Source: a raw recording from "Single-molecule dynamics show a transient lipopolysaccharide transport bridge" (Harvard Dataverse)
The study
TIRF movies of bacteria (inferred to be live Escherichia coli) with one dye-labelled subunit (LptA, B, C, D or E) of the machine that carries lipopolysaccharide from inner to outer membrane. Recordings at 0.1 s per frame are for tracking; slower ones are for spot lifetimes. Some conditions induce LptC variants or an LptC-LptA fusion, or inhibit LpxC, each with controls.

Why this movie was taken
It is one of several recordings of labelled LptB, the cytoplasmic ATPase of the inner-membrane complex, in cells carrying arabinose-inducible extra wild-type LptC. This is the uninduced control, without arabinose; nothing is added during filming. Yellow to white: LptB. Blue: cell bodies from one inverted phase-contrast still taken about 21 s earlier and repeated in every frame, so it cannot show change and may be offset. 150 frames, 0.10 s apart, 0 to 15.2 s, are the start of a 51 s recording. The crop is 30.7 µm wide, 0.080 µm per pixel, spot-rich, lightly smoothed and background-subtracted, with fixed contrast and no bleach or drift correction. Only the coverslip side is lit. Spots may also vanish by bleaching, blinking or leaving the lit zone; some may be dye on the glass. Brightness and counts are not comparable between movies.

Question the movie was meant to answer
Where do LptB spots appear, how do they move and how long do they stay visible without induced extra LptC, for comparison with induced cells?

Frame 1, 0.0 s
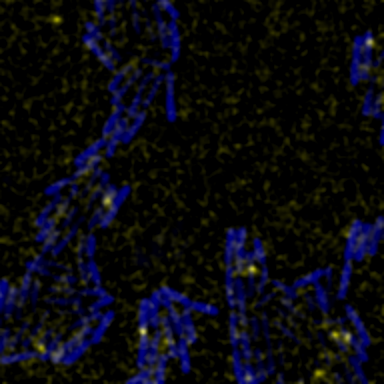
These rod-shaped bacteria, presumably *E. coli*, lie packed side by side in small clusters, and each must keep supplying lipopolysaccharide (LPS) to its outer membrane. Other work shows how: two LptB subunits on the cytoplasmic face bind and hydrolyse ATP, driving LptF and LptG to extract LPS from the inner membrane. LptC passes it to an LptA bridge across the periplasm, and LptDE inserts it into the outer surface. LptB has no membrane span of its own, so a slow, compact LptB spot probably reports a membrane-bound complex, whereas free cytoplasmic LptB should move too fast to form a sharp spot. If the bridge tethers that complex to the outer membrane, it should move less than an unbridged one. The experiment follows this mobility and spot lifetime at the normal LptC supply, because the extra copy is uninduced.

At this first moment, about ten LptB spots stand out, mostly over cell clusters, and many cells show none, as expected if only a few molecules are labelled or lit. In the close-up, one spot lies in a cell near its cluster's edge while most neighbours lack a distinct one. Another, far from any cell, is probably dye on the glass. One frame cannot show which spots are bridged or moving.

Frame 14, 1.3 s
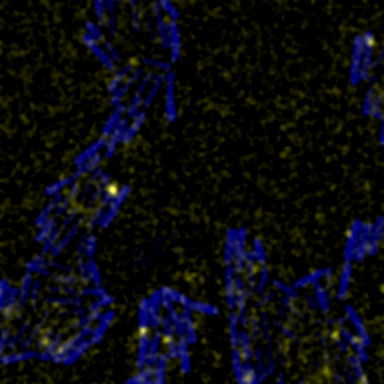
LptB already shows two kinds of motion. In the cell near its cluster's edge, the spot shifts about 1 µm along the cell's long axis over 1.3 s, mostly in one direction, dimming and returning on the way before becoming bright and compact. If it is one molecule, this fits LptB carried by a membrane-bound complex diffusing in the inner membrane, probably without a bridge. So short a track cannot show directed transport, and the dim moments allow a swap between molecules.

By contrast, the spot at the edge of the neighbouring cluster stays in place throughout, as do one in the upper-right cells and one among the lower-right cells. Tethering through a bridge would explain that, but so would dye stuck to the glass. Another spot, in the tall cluster, stays bright within about 0.4 µm for 0.8 s, then weakens and is lost by 1.3 s; this could be complex movement or disassembly, bleaching or blinking. The off-cell spot brightens and is gone by 1.2 s without moving, so a disappearance alone does not mean LptB was released.

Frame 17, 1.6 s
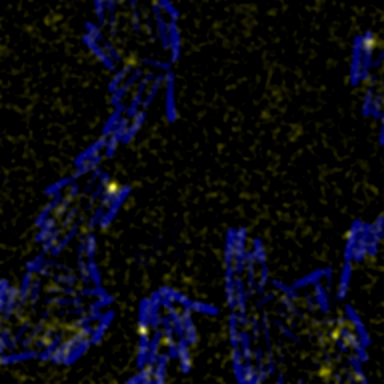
The LptB spot that had travelled along its cell now nearly stops. It stays bright and compact close to the cell's end and drifts less than about 0.2 µm in 0.3 s, much less than its earlier pace would suggest. A membrane-bound complex could slow like this if its LptC had just docked onto an LptA bridge. However, the curved pole could also confine it or hide its motion, and free diffusion includes such short lulls. A bridge is therefore only a guess unless the spot stays put much longer.

The spots at the edge of the neighbouring cluster and in the upper-right cells both weaken around 1.5 s and recover in place by 1.6 s, so one dim frame need not mean LptB has left. Low among the packed lower-right cells, LptB becomes bright at 1.4 s, then dims but holds its position. A spot within about 0.3 µm of this site was bright from 0.2 to 0.5 s, so a dye recovering from a blink, or the same complex returning to the lit zone, explains this more simply than a new LptB joining a membrane complex.

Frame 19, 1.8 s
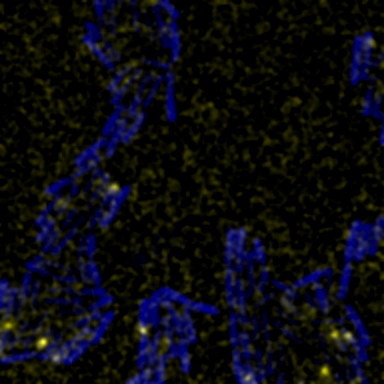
LptB signals flicker within 0.2 s without clearly leaving their sites. The spot near its cell's end stays bright and still at 1.7 s, then drops sharply to a dim, broader remnant about 0.2 µm away. Bleaching or blinking partway through the exposure, a small movement that blurs the spot, or movement around the pole out of the lit zone could explain this. The drop neither supports nor rules out docking onto a bridge. The spots in the upper-right cells and at the neighbouring cluster's edge vary by no more than they have since the start, so both still look anchored.

In the lower-left cluster, LptB that has flickered weakly in one place brightens to a compact spot and shifts only about 0.3 µm, as a membrane-bound complex slowing or coming closer to the glass might. A new spot appears nearly 3 µm from it, probably LptB in another complex. Among the lower-right cells, two spots about 1 µm apart are visible together at 1.8 s. Both sites have been lit on and off since the first frame, so these are two separate, lasting emitters rather than a new arrival or one jumping molecule.

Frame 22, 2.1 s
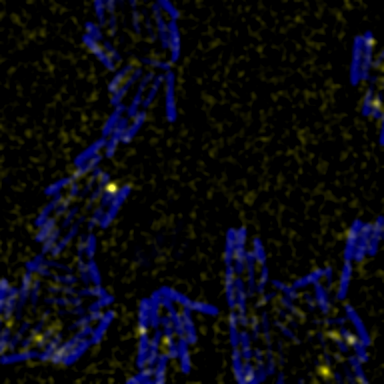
The LptB spot near the mid-chain cell's end is back, so its drop at 1.8 s was probably a brief blink, blur or partial loss from the lit zone, and permanent bleaching of a single dye no longer fits unless a second molecule replaced it. It brightens at 1.9 s, weakens, and is brightest at 2.1 s, within about 0.3 µm of the same place. This longer stay makes tethering of the complex through an LptA bridge somewhat more plausible, but the pole could still confine it. A spot low in the lower-right cells also recovers near its old site.

In the lower-left cluster, a bright LptB spot drifts only about 0.4 µm before dimming. Beside it, an elongated signal appears at 2.0 s and is largely gone at 2.1 s, possibly LptB moving fast enough to blur within one exposure, though noise could contribute. LptB reappears in the lower of the upper-right cell groups, where a signal had flickered during the first second, within about 0.5 µm of the same place; one frame cannot tell rebinding from a blink.

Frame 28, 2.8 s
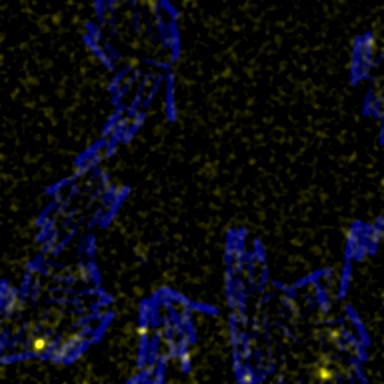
LptB near its cell's end holds within about 0.2 µm until 2.6 s, then weakens and is no longer distinct at 2.8 s. Including the earlier blink, it has stayed there for roughly 1.3 s after moving about 1 µm, longer than a momentary lull. That keeps capture of its complex by an LptA bridge plausible, but polar confinement still fits. It disappears without a visible step away, so bleaching, another blink or leaving the lit zone are as likely as LptB release.

In the lower-left cluster, LptB fades after 2.1 s; a diffuse signal at 2.7 s gives way to a bright, compact spot at 2.8 s, about 0.4 µm from the earlier one. The same molecule slowing or recovering from a blink, or another joining a membrane complex, could explain this. The spot in the lower of the upper-right cell groups lasts only about 0.3 s, whereas the lowest lower-right spot stays within about 0.2 µm, as a tethered complex or stuck dye would.

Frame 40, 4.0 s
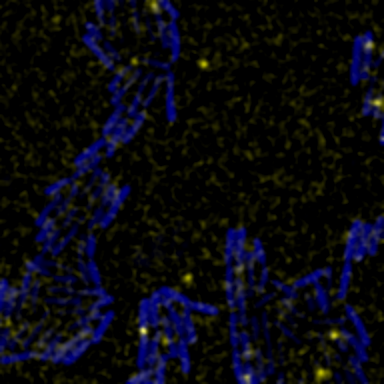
Some LptB stays confined while signals elsewhere turn over, as expected if the cells hold both bridged and unbridged complexes, though motion alone cannot assign either state. In the lower-left cluster, LptB wavers in brightness but stays within about 0.5 µm until 3.8 s, then is lost by 4.0 s. That second of confinement fits a tethered or slowly diffusing membrane complex; its loss could be release, bleaching, blinking or leaving the lit zone.

The spot at the neighbouring cluster's edge has now held its site for about 4 s despite dimming at 3.6 s, which fits a stable bridge but equally dye stuck to glass. The lowest lower-right spot is lost around 3.4 s, then returns weakly within about 0.2 µm, favouring a blink over LptB release, although another LptB could have occupied the same complex.

At 4.0 s, LptB appears in the lower of the upper-right groups. Two spots well away from cells appear too, probably dye on the glass, so sudden appearance alone cannot indicate complex assembly.

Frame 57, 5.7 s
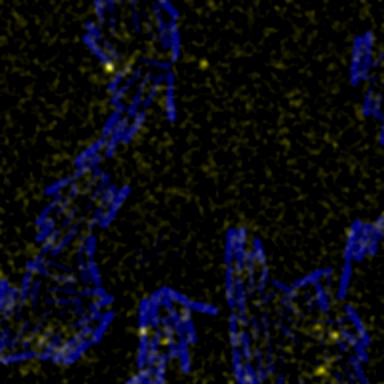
LptB settles at a new site in the upper-left cluster, as it would if a membrane-bound complex had slowed or become tethered. A weak signal near a cell's end at 4.9 s becomes bright but diffuse at 5.1 s and is compact within another 0.1 to 0.2 s, shifting only about 0.3 µm by 5.7 s. So gradual a rise probably reflects slowing or entry into the lit zone and could mark docking onto an LptA bridge, but polar confinement also fits. A second LptB spot among nearby cells, distinct only at 5.4 to 5.5 s, shows a much briefer encounter or blink.

The long-held LptB spot in the upper-right cells drops away between 4.4 and 4.6 s after about 4.5 s at one site, with no lasting shift. Its complex could have come apart or left the lit zone, but bleaching is just as good an explanation. In the lower of the upper-right groups, LptB is about 0.8 µm away by 4.3 s and lost by 4.6 s; if one molecule, this suits an untethered complex. One off-cell spot stays fixed throughout, flickering like the long-lived spot at the neighbouring cluster's edge, so immobility alone cannot prove bridging. The lowest lower-right signal fades and returns over a range of about 0.8 µm, more than a firmly tethered complex or stuck dye should cover, so slow diffusion combined with blinking or exits from the lit zone fits better.

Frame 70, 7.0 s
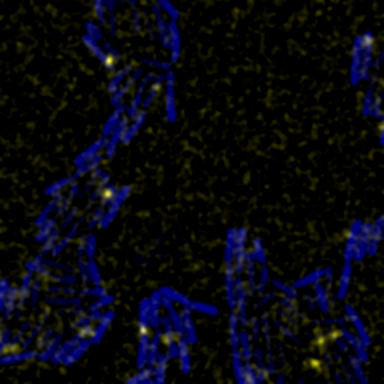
LptB in the upper-left cluster is confined but not fixed: its spot creeps about 0.5 µm near the cell end by 6.6 s, dims and returns in place. The spot at the neighbouring cluster's edge does not shift, so this is not stage drift. Dye stuck to glass now looks unlikely, and a slowly diffusing or loosely tethered membrane complex fits better than firm docking. Confinement on this scale need not mean a bridge: TonB, another inner-membrane protein with outer-membrane partners, stays within a region about 0.27 µm in radius even without ligand on its partner [PMC5147803]. The lowest lower-right LptB moves about 0.7 µm, again as a mobile membrane complex would.

In the mid-chain cell that hosted LptB at the start, LptB reappears at 5.8 s after 3 s of darkness, blurs, sharpens at 6.4 s, almost vanishes at 6.8 s and is bright at 7.0 s, all within about 0.5 µm. Blinking or local motion explains this more simply than repeated release and rebinding. Farther up the chain, LptB flashes again at 6.5 s within about 0.2 µm of its 5.4 s site and stays within 0.4 µm.

The off-cell spot disappears within one frame at 6.9 s after about 2.9 s. A fixed dye on the glass can therefore mimic a seconds-long bound visit ending in sudden release.

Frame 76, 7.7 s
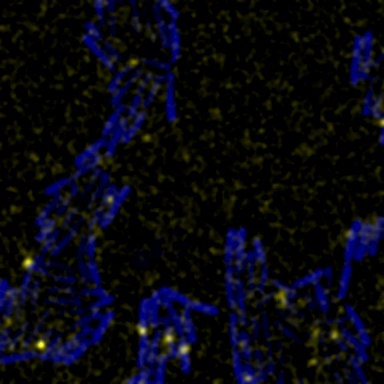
LptB comes into view at several sites while an older confined molecule disappears, so each spot probably reports one visit in a constantly renewing population. In the upper-left cluster, LptB stays nearly fixed until 7.3 s, weakens at 7.4 s and is lost by 7.5 s, about 2.4 s after first becoming bright. It takes no visible step, so bleaching or blinking competes with release. The weak spot about 2 µm away is not where it went: that dim emitter has flickered at one fixed site since the first frame and is separate, perhaps dye on the glass.

In the cluster with the long-lived edge spot, LptB shifts by a few tenths of a micrometre around 6.5 to 6.8 s, fades, then brightens from 7.1 to 7.3 s and holds its site despite dimming at 7.5 s. Among the lower-right cells, LptB sharpens at 7.2 s, stays put until 7.5 s, then turns diffuse, perhaps regaining mobility after a brief capture. LptB midway along the chain creeps about 0.5 µm, suiting loose confinement. In the lower-left cluster, a site dark for more than 3 s relights at 7.5 to 7.7 s. On that cluster's margin, a signal strengthens over three frames while shifting about 0.3 µm; entry into the lit zone or slowing fits better than a one-step blink recovery.

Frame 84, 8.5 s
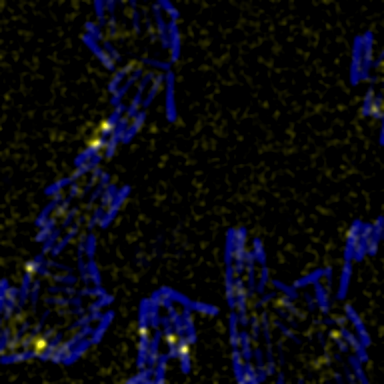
LptB appears at two neighbouring sites along the upper part of the left-hand chain, probably as separate membrane complexes slow down or enter the lit zone. One strengthens from a weak signal at 8.2 s to a bright spot at 8.4 s; the second is faint then and bright at 8.5 s. They lie about 1.6 µm apart and are visible together, so one jumping molecule is excluded. Each shifts by roughly 0.3 µm between frames, suggesting slow diffusion rather than firm bridging. Dye recovery could also explain their onset.

In the lower-left cluster, the bright LptB near the lower edge dims, broadens and moves about 0.5 µm at 8.0 to 8.1 s, then is back within about 0.1 µm of its old site by 8.3 s. A short excursion of a loosely confined complex, blurred within the exposure, explains this better than a pure blink. LptB in the mid-chain cell weakens from 7.7 s and is lost by 8.0 s over several frames while still shifting, so movement out of the lit zone fits at least as well as one-step bleaching. In the neighbouring cluster, a dim LptB spot that had held one site from the start is now about 0.4 µm away and brighter, either the same complex moved or a second one beside it. The edge spot there keeps its site, still compatible with a bridge or stuck dye.

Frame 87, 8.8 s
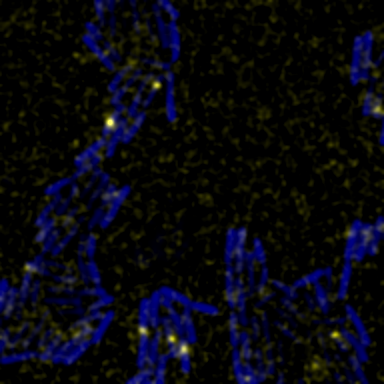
LptB is lost from two sites in different ways. In the lower-left cluster, the spot near the lower edge stays bright at 8.6 s, then falls to a faint trace at 8.7 s with no step away. One-step bleaching explains this well, but this site has gone dark and relit before, so two dark frames cannot establish release. In the upper chain, the lower of the paired spots dims at 8.7 s and is gone by 8.8 s, while its partner stays bright and creeps about 0.4 µm in 0.3 s. That motion supports slow diffusion of a membrane complex.

Farther up the chain, LptB flashes at 8.8 s more than 6 µm from the lost partner, too far and across too many cells to be that molecule. It returns instead to within about 0.2 µm of the site lit at 5.4 and 6.5 to 7.0 s. A recurring site suggests one dye blinking there, or LptB repeatedly coming back to the lit face of the same cell.

Three LptB spots in the neighbouring cluster hold their sites, as bridged complexes or stuck dye would. Among the lower-right cells, LptB weakens at 8.6 to 8.7 s and returns in place, again favouring a blink.

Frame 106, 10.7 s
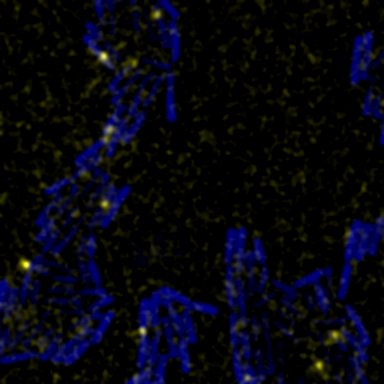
LptB stops at one site and breaks loose at another. On the lower-left cluster's margin, LptB brightens and moves about 0.5 µm one way by 9.4 s and about 0.7 µm back by 10.0 s, in steps of up to 0.3 µm per frame, without going dark. It then holds within about 0.1 µm to 10.7 s. Capture of its complex by an LptA bridge could do this, as could a cell end or adhesion to the glass, because the spot stops at the very edge of the cell outline.

In the neighbouring cluster, the opposite happens. The inner spot that had been fixed since about 7.2 s dims at 10.1 s, is nearly dark at 10.2 s, then lies progressively farther along the same short cell, about 1 µm away by 10.5 s, before vanishing. If it is one molecule, this is what release from a tether would look like; a swap in the dark frame is the alternative. The dimmer inner spot flickers from 9.1 s and is lost after 9.6 s in place. The edge spot has lasted nearly 11 s without moving.

In the upper chain, LptB is lost by 9.1 s, returns at 9.8 s near its old site, then shifts about 0.5 µm and blurs, which could be an unbridged complex or a second emitter. Upper-left LptB returns at about 9.1 s after 1.5 s of darkness, and dims and recovers within about 0.7 µm. LptB also becomes distinct again in the mid-chain cell.

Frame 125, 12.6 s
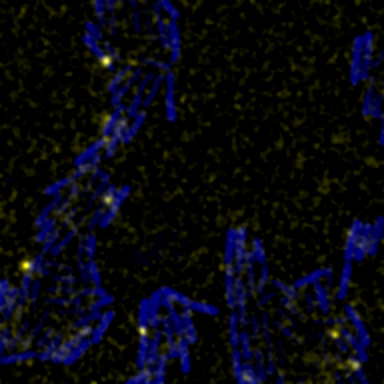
LptB now shows a range of mobility. In the upper chain, the blurred signal resolves by 10.8 to 11.0 s into two simultaneous spots, about 1.9 µm apart at 11.3 s, so separate complexes share this stretch. The lower shifts about 0.6 µm and returns, as slow diffusion would allow, while the upper fades at its site by 12.0 s.

LptB in the mid-chain cell creeps about 0.6 µm, and upper-left LptB shifts about 0.4 µm between 11.6 and 12.0 s, then stays within 0.1 µm at its cell's end. The lower-left margin spot has stayed within about 0.1 µm since 10.0 s, as still as the off-cell dye was on the glass. That strengthens the case for firm attachment, but tethering through a bridge and sticking to the glass would look the same.

Among the lower-right cells, one LptB that has wandered slowly since 8.9 s drifts about 0.7 µm further and is lost after 12.2 s. The spot sharpening about 3 µm away is probably another molecule, because a weak signal was already there at 11.6 s while the first was bright. On the far side of the lower-left cluster, LptB flickers within about half a micrometre from 11.5 to 12.5 s, another short visit.

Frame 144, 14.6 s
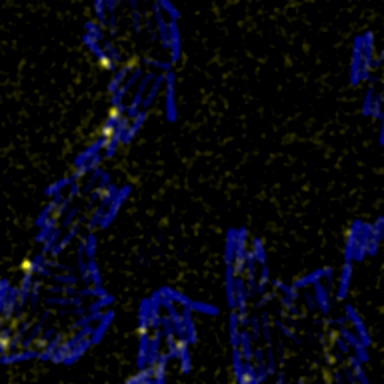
Several LptB molecules, probably in separate membrane complexes, share the crowded upper chain. From 13.0 to 13.7 s up to three signals lie within about 2 µm, and at 14.6 s two compact spots stand about 1.5 µm apart. Between 13.7 and 14.0 s the brightest signal appears about 0.9 µm away, but a weaker spot was already near there. Rapid diffusion and one dye dimming as its neighbour brightens therefore fit equally well, and this group cannot yield a reliable single-molecule track.

Isolated LptB is steadier. The lower-left margin spot has now held its site for about 4.6 s, and the upper-left spot has stayed within about 0.2 µm since 12.0 s. Both could be tethered, but polar confinement or stuck dye remain possible. The neighbouring cluster's edge spot persists to 14.6 s despite flickering. At the far side of the lower-left cluster, a bright LptB holds its site from 13.5 to 14.2 s, then moves about 0.6 µm, as a complex regaining mobility might.

Mid-chain LptB falls to background within a frame or two after 12.6 s with no visible step away, and the lower-right spot that had sharpened at about 12.5 s is lost by 13.7 s; bleaching, blinking or release could explain either. The other lower-right LptB keeps the same site it has held from the start, dimming briefly near 14.5 s.

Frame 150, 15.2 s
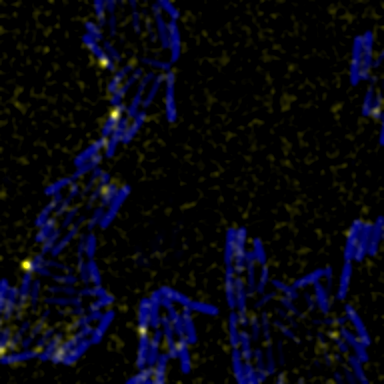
LptB near the top of the crowded upper chain stays within about 0.3 µm: it dims at 14.8 s, recovers by 15.0 s and is bright at 15.2 s. That favours a blink in a confined complex, although another LptB could replace it. Three signals are visible at once at 14.9 s, so at least three emitters share this stretch; the middle one fades by 15.2 s with no clear step away.

The lower-left margin and upper-left spots still hold, for about 5.2 and 3.2 s, as tethered complexes might. In the neighbouring cluster, the edge spot persists while an inner one brightens nearly in place, then drops at 15.0 s. The fixed lower-right spot has also lasted from the first frame to the last with no step down. Single dyes away from cells lasted from one frame to about 3 s, so emitters this durable may carry several dyes or be particles on the glass, and are weak evidence for 15 s bridges. LptB lights up once more in the mid-chain cell, its fourth visit there, and in the upper-right cells.

Without induced extra LptC, LptB therefore shows both sustained confinement and shorter visits, often returning to the same cells. This excerpt cannot establish bridge lifetimes: long stays are cut off, and many losses could be photophysical.

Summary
LptB is the ATPase that powers LPS extraction from the inner membrane. Other work shows that LPS then passes through LptC and an LptA bridge to LptDE. Compact, slow spots probably report LptB in membrane complexes, and confinement could reflect bridging.

LptB in a mid-chain cell moved about 1 µm along the cell during the first 1.3 s, then stayed near its end until about 2.6 s. An upper-right spot held its site until 4.5 s. From 5.1 to 7.4 s, LptB in the upper-left cluster crept within a confined area before vanishing. On the lower-left margin, LptB moved about 0.5 µm out and 0.7 µm back between 8.8 and 10.0 s, then stopped and stayed within about 0.1 µm to the end. In the neighbouring cluster, LptB fixed since 7.2 s did the reverse: it shifted about 1 µm along its cell from 10.1 to 10.5 s and was lost. The upper-left spot held from 12.0 s. Five spots, the edge spot brightest, kept their sites from 0 to 15.2 s. The population therefore mixed mobile, loosely confined and fixed LptB.

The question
The movie answers this partly. LptB appears mostly over cells, with only a few cells showing a spot at once and several spots near cell ends (7.0, 15.2 s). Its motion ranges from about 1 µm in 1.3 s (0.0–1.3 s) to less than 0.1 µm over 5 s (10.0–15.2 s). Visible stays run from one or a few frames to about 2.4 s (upper-left), 3 s (inner spot of the neighbouring cluster) and 4.5 s (upper-right); the margin and upper-left spots had been still for 5.2 and 3.2 s when the excerpt ended. The five spots lasting throughout may be stuck particles or dye: off-cell dyes lasted at most about 3 s, and one vanished in a single frame. True lifetimes remain open because of blinking, bleaching and cut-off stays. Confinement alone does not prove a bridge, since TonB is also confined, to about 0.27 µm in radius, in the inner membrane [PMC5147803]. Any effect of extra LptC requires the induced movies.

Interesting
1. LptB returns to the same places. The mid-chain cell lights up four times with dark gaps of about 2 to 3 s, and one up-chain site at 5.4, 6.5–7.0, 8.8 and 9.4–9.7 s. Leaving out fixed spots, 23 of 41 bright visits began within 1 µm of an earlier one, against about 5 expected if sites were random over the cells. Confidence in the recurrence is high; in favoured bridge sites, low, because one blinking dye, unequal labelling or closer contact of some cells with the glass would do the same. Test: map many tracks onto cell outlines with LptD imaged alongside, and repeat in fixed cells.

2. LptB may switch state within one visit. The margin spot goes from mobile to still at 10.0 s without going dark, as if its complex were captured, and the inner spot of the neighbouring cluster goes from still to mobile at 10.1 s, as if released. Confidence is moderate for the arrest and low for its cause, because the arrested spot sits at the cell's edge and could touch glass, and the released one has a dark frame. Test: two-colour tracking with LptA, and LptA depletion, which should reduce arrests if bridges cause them.

3. LptB spots often dim and recover in place. This may be dye blinking, or one of two labelled subunits in an LptB dimer going dark; an off-cell dye flickers too, so no biology is required. At 8.0–8.1 s, dimming came with a 0.5 µm excursion, so motion blur contributes. Confidence is moderate for blinking and low for dimers. Test: vary laser power, image fixed cells, and count brightness steps at different labelling densities.

